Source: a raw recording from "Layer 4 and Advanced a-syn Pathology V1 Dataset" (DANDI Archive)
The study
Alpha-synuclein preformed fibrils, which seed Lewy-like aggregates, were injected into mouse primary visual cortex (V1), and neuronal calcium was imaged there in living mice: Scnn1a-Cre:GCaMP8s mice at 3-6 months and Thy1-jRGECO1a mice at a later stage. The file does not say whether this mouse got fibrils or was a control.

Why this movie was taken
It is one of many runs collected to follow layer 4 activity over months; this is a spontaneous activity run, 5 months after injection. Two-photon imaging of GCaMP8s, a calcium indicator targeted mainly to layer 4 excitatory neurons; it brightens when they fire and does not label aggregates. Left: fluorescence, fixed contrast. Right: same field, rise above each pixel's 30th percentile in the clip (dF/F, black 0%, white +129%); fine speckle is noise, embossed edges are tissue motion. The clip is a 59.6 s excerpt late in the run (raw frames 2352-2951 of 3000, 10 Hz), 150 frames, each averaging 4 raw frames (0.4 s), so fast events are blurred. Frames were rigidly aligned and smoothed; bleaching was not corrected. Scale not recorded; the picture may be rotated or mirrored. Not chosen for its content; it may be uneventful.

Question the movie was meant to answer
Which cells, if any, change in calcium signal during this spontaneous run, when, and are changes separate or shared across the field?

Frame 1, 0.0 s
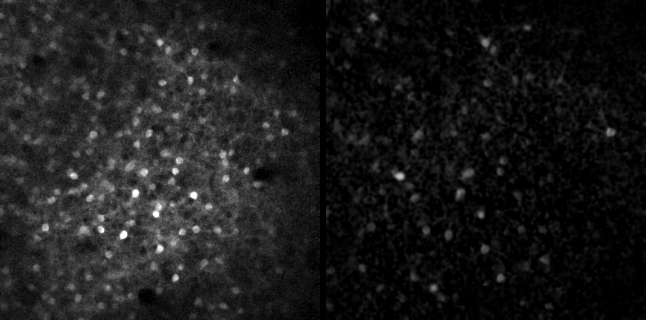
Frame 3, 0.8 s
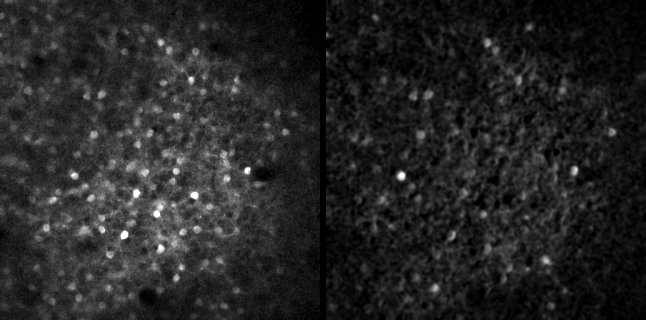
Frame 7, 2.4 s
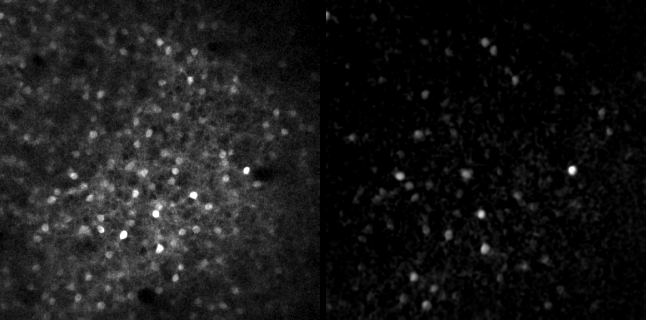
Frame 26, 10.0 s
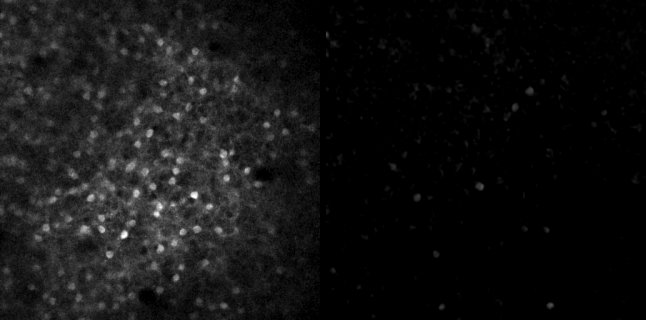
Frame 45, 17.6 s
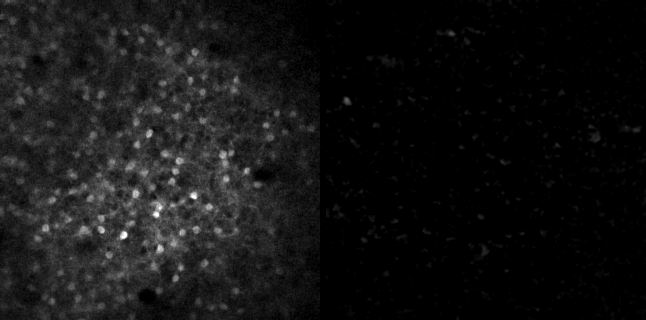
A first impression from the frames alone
Shared activity comes in episodes about 20 s apart. Seen: raised epochs begin near 0, 21, 41 and 57-59 s. Quiet epochs fall between them, with sparse somata and flat or low neuropil around 11-18, 32-37 and 53-55 s. Within episodes, shorter pulses recur a few seconds apart (23.2 and 26.4 s; 44.4 and 49.6 s). The notes list these rises singly and do not describe a slow envelope. Known: arousal and neuromodulatory tone fluctuate on infraslow time scales and modulate cortex. Inference: a slow arousal-like cycle of roughly 0.05 Hz could gate when input recruits cells. Three cycles in one minute could be chance, and a slow focus or haemodynamic oscillation could mimic it.

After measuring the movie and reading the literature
Visual cortex cells brighten together in irregular episodes
In this one-minute recording up to a third of the measured nerve cells in the mouse visual cortex brightened together in a few episodes separated by quieter spells, but the roughly 20-second rhythm the first reader saw cannot be told apart from ordinary slow random fluctuation.

The first reader proposed shared activity in episodes about 20 s apart, perhaps gated by arousal. What that needs first, the full 300 s with pupil and running, was not available, and what could be tested in 60 s did not establish a rhythm.

The episodes themselves are real. After subtracting the whole local neuropil signal, up to 62 of 187 somata are raised in one frame, against at most 2 of 187 false sites placed in neuropil; from 10 to 20 s only 2-4 are raised on average. My earlier peak of 100 included neuropil. The cells act together far beyond independently shifted cells (variance 210 against 34.9), and the two random halves agree (r=0.84). Shorter pulses at 23.2, 26.4, 44.4 and 49.6 s sit inside the episodes.

The episode at 22-31 s and that at 41-52 s use largely different cells (r 0.05-0.12 between, about 0.7 within). This does not hold throughout: the cells at 0-3 s partly return at 44-59 s (r 0.30-0.49), and 49 and 59 s share a pattern (0.56). Different cells speak against a single focal shift, but the recurrence leaves some room for one.

The spacing is weak. Only two onset intervals are complete, 19.2 and 13.2 s, and about 24 cells remain raised in the supposed gap at 53-55 s. The 0.05 Hz peak has p 0.03-0.05 in a band chosen afterwards and 0.09-0.48 after scanning; the fixed-band test would find only 65% of true gates. None of 5 other movies shows a significant 20 s cadence after scanning; one, from the same mouse, has a similar peak. An excerpt of about three cycles can make irregular clustering look regular.

Arousal is untested. Tissue motion is lower in active frames (0.077 against 0.254 px/frame), opposite to a simple movement-driven rise. V1 may hyperpolarise after arousal, but the relation repeats clearly in none of 5 movies and reverses in one. Quiet and motion are nearly confounded from 10 to 20 s, with 3 still frames of 25. Within still frames alone, cells and neuropil still rise together (r=0.90).

Infraslow shared modulation tied to arousal is known (PMC6458908). What remains is one instance of irregular co-activation in layer 4 in one recording; its cause, and any fibril effect, is untested.

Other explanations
1. A true ~0.05 Hz arousal-like gate: about 15%. FOR: peak here and in rec_16238948. AGAINST: scan-corrected tests, 2 unequal complete intervals, 0 of 5 significant repeats. Pupil, running and LFP are not available, so arousal is untested. Tissue motion runs against a simple movement-driven rise: 0.077 px/frame in 41 active frames, 0.254 in 50 quiet frames, r=-0.59 with count; full-subtraction count 29.1 in still frames, 10.6 in moving frames. In the others r with count is -0.08, -0.09, -0.31, -0.14 and +0.47.
2. Focus, depth or motion: about 5% as the main cause, but this is not fully tested, because no depth stack exists and the 10-20 s gap has only 3 still frames out of 25 (count 2.3), so quiet and motion are nearly confounded there. AGAINST: neuropil and count stay correlated within still frames (r=0.90, 75 frames) and moving frames (0.75); image similarity explains 5% of neuropil variance, residual shift 28%, both 36%. FOR: structure correlation in low-variance pixels is lower in active epochs (0.935-0.948 against 0.961, r=-0.70), and a model that includes image amplitude reaches R2=0.83, though amplitude tracks brightness itself. The recurring pattern at 0-3, 49 and 59 s could also reflect a similar depth.
3. Laser or detector gain: about 2%. Gain differs between cells and places, and false sites stay flat after subtraction. Dim regions and vessel shadows do follow by 15-25%, as out-of-focus neuropil would.
4. Haemodynamic absorption: about 3% as main cause; cell-specific transients argue against it, a small part is not excluded.
5. Fibril-induced synchrony: not testable, injection not stated.

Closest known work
Nearest, opened (passages): PMC6458908 (Okun 2019): infraslow (0.01-1 Hz) firing changes, shared among neurons, largely determined by arousal. Same: slow shared modulation. Differs: mouse prefrontal spikes, long recordings with pupil, a substantial share of anticorrelated cells. Left as new: only one more instance, in layer 4 of V1, without an arousal measure.
Also opened as passages: PMC5883328, V1 depolarises then hyperpolarises with arousal, widefield voltage. PMC5030095, layer 2/3 and 4 calcium imaging; excitatory cells largely non-responsive to locomotion in darkness. PMC10089924, slow 0.01-0.03 Hz norepinephrine fluctuations and state changes in mouse visual cortex. PMC5648115, infraslow (0.009-0.08 Hz) calcium and haemoglobin connectivity agree; widefield. PMC8643497, fibril-seeded mice, layer 2/3 S1: more activity and whisking-related correlation, stationary correlation unchanged.
Not opened, abstract only: PMC5519560, neuropil fluctuations coherent across V1; PMC8376248, spontaneous V1 ensembles.

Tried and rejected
0.05 Hz peak as a rhythm: lost on scan correction. First count of 100 of 187 cells: partly neuropil, replaced by 62 of 187. 'Each episode recruits different cells': too wide; holds for two episodes only. Depth model with image amplitude (R2=0.83): circular. Motion as a general driver: not repeated.
PROCESSING. Frames average 4 raw frames (0.4 s), which hides fast events but cannot make 20 s episodes. The right panel was not used for measurements. The 60 s excerpt can make irregular clusters look periodic, and sets the quiet reference (30th percentile). Integer-pixel alignment leaves a sub-pixel residue from which I unwrapped motion, so jumps above half a pixel are underestimated; the image halves agree (r=0.98-0.99), and the circular-shift p (0 of 131) is optimistic with about three slow cycles. Somata were picked partly on the 97th-percentile image, which favours active cells. A check failed on a library argument and was redone as a check.

